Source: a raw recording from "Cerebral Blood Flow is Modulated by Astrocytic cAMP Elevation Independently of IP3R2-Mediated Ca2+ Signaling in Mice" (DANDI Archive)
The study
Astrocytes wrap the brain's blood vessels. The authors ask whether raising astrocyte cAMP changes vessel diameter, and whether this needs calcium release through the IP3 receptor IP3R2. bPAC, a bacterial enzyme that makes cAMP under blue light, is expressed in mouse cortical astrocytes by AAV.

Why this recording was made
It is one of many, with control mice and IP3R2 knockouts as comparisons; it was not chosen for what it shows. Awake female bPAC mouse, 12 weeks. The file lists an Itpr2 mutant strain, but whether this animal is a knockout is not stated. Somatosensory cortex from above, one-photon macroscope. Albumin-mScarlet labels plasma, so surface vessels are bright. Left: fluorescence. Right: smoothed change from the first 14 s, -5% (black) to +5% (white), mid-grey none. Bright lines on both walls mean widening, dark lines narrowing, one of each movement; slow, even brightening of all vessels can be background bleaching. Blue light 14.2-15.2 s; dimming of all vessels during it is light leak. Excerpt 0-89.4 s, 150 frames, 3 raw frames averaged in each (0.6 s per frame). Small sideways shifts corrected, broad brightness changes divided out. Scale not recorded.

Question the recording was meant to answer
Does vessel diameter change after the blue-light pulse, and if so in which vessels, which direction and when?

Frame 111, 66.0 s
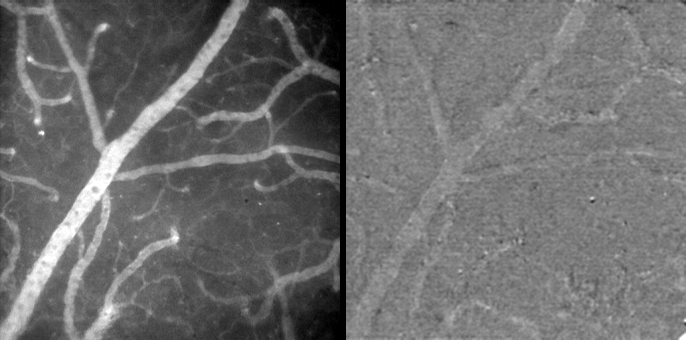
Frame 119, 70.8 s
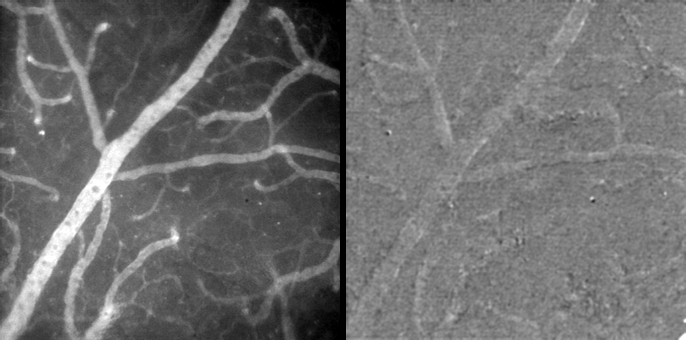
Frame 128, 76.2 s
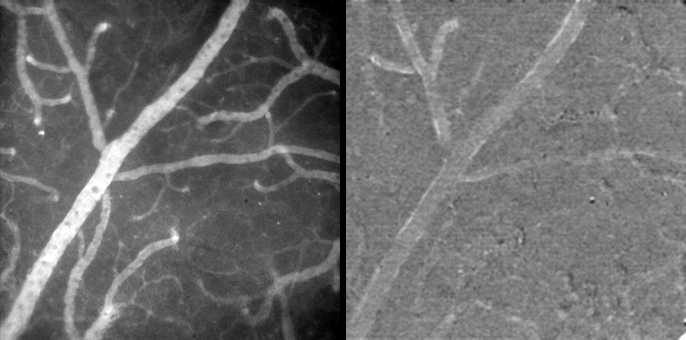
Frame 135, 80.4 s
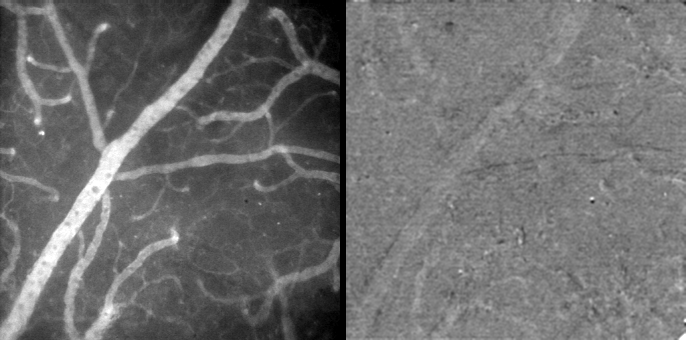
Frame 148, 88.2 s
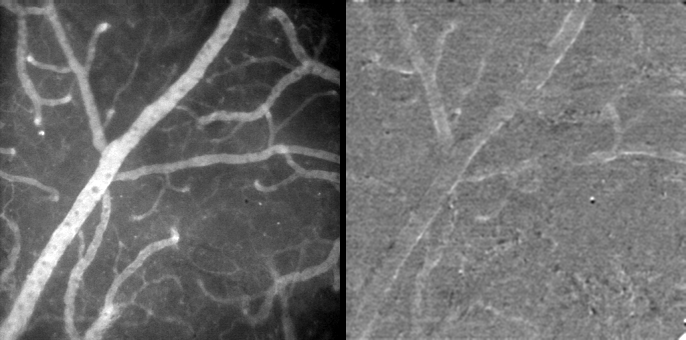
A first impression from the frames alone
Largest widening of the movie is nearly private to one tributary, about a minute after the pulse. Frames show: from 72.0 s the vessel from above fills, reaches about 11% wide along both walls at 76.8 to 78.6 s, and is back near baseline by 80.4 s; offshoots join, the trunk reaches only about 2%, the side branch at most about 2% before narrowing to about -4%. Earlier swings were shared by both branches, so this one differs. The summary notes a transient near the same time in a second recording of this mouse and in another bPAC mouse but not in two controls. Inference: local inflow to the cortex drained by this tributary, a delayed regional response to astrocytic cAMP, or a behaviour-driven event; one trial cannot separate them.

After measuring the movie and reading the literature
One brain artery branch briefly widens, cause unknown
About a minute after a light pulse, one branch of a surface vessel tree that behaves like an artery widened by about a tenth for three seconds while most of a sister branch barely changed; this is most likely an ordinary dilation in an awake mouse, but its cause was not recorded.

What is seen. In one recording of one awake mouse, a surface vessel entering from above and its two offshoots widen about a minute after a blue-light pulse. The vessel reaches about 12% at 76.8-78.6 s and is back by 80.4 s. Both walls move out, 0 of 14 other vessels widen by more than 0.6%, and two segmentations agree. Frame averaging, smoothing or brightness division could not make this.

Which vessels. 'Nearly private to one tributary' needs narrowing. 5 of 5 segments of the vessel and offshoots widen by 4.6-12.7%, and 7 of 7 trunk segments by 1.1-3.3%; 2 of 4 side-branch segments widen and 2 are flat. By hand segments the trunk above the junction gains 0.68 px, near the change in the top vessel. The contrast with the middle of the side branch is still strong: that branch normally predicts the top vessel (R2 0.84), but here falls 9.5% short. 'Tributary' is doubtful: all these vessels share fast oscillations that 13 of 14 others mostly lack, as arterioles do. Blood inflow from drained cortex then does not fit; a dilating feeding branch does. Arterial identity is inferred.

Does it follow the light? Untested, because only part of one trial per field is available. The same mouse's other field dilates at 74.4-79.8 s, and no circular shift of 114 matched better. That is against pure coincidence. But there the sampled branches all widen, for twice as long and earlier. In those frames 0 of 2 other bPAC mice and 0 of 2 controls are raised. Dilations of similar size occur at other times in both other bPAC mice, and one control dilates 14.6% just after the light.

Cause. Most likely an ordinary spontaneous or arousal-linked arteriole dilation (about 65%), but this is inference. A movement cause was tested and not supported: small tissue displacements cluster at 63-72 s, yet dilation does not follow displacements more than chance in this movie (p 0.72, 0.43) or the other two testable ones. A delayed cAMP response and an unrecorded event in this mouse's sessions remain (about 15% each).

Literature. The nearest paper opened, PMC10487464, identifies arterioles by spontaneous diameter changes in the same preparation and reports light-evoked dilation in controls. Behaviour-linked, spatially unequal dilation is described in PMC7556878, and fidget-driven dilation in PMC8802326. The source paper could not be found; the record does not mention the event. What is left as new is one instance and an unexplained timing match in one mouse.

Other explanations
1. Delayed regional response to astrocyte cAMP, about 60 s after light (about 15%). For: the same-mouse match (0 of 114 shifts better; half-maximum midpoints 77.4 and 77.1 s). Against: half-maximum onset differs by 1.8 s and duration is double; only part of one tree in one field and all sampled branches in the other; 0 of 2 other bPAC mice raised in those frames. Controls number only two.
2. Unrecorded event in this mouse's sessions at a similar time (sound, shutter, touch) (about 15%). For: same timing match, confined to one mouse. Against: no record of it; onsets differ.
3. Passive filling of a vein from the cortex it drains (about 3%). Against: speed, shared vasomotion, trunk above the junction widening more than below.
4. Motion, focus or processing artefact (about 2%). Against: both walls move out, 0 of 14 other vessels widen, two segmentations agree.

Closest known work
Nearest: PMC10487464 (passages opened), near-identical set-up (albumin-mScarlet, thinned skull, macroscope, blue LED on awake mouse cortex). Arterioles were recognised by shape and spontaneous diameter changes over 10 min; light evoked dilation within 10 s in opsin mice (14.5%) and controls (17.9%), attributed to startle. Same: spontaneous arteriole dilation, early dilation in controls. Differs: Gq receptor, not bPAC; no one-branch event in the passages read.
PMC7556878 (passages opened): locomotion dilates pial arterioles by about 20%; large spontaneous dilations; it cites that arteries in the forelimb/hindlimb area dilate more in locomotion than arteries just outside. Differs: two-photon, movement recorded.
PMC8802326 (passages opened): fidgeting, whisking and twitches drive arterial dilation and can swamp evoked signals. Differs: a guide.
Left as new: only the single instance here, and the unexplained same-mouse timing match.

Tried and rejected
Movement as the shown cause: tested against circular shifts and not supported. Focus, motion and bleaching: rejected on wall positions and the 14 other vessels. Identical timing in the two fields: midpoints agree but onset (76.2 against 74.4 s) and duration (3 against 6 s) differ. Strict privacy: rejected, and the same mouse's other field shows a tree-wide event. Hand segment 'ctrl_left' merged two vessels and was not used. One script failed on syntax and was rerun. Flow direction cannot be tested at 0.6 s per frame.
PROCESSING: averaging 3 raw frames (0.6 s) cannot create a 3 s, five-frame event but can blunt its peak. Widths come from the left panel, not the smoothed change panel. Division by broad brightness is slow in space and could not move both walls of one vessel; it does remove any global brightness cue, so constant mean brightness proves nothing. Saturated pixels are 0.1%. Slow width drifts to -2.5% in some other vessels may be processing. The excerpt is the real limit: it hides the rate of spontaneous events.

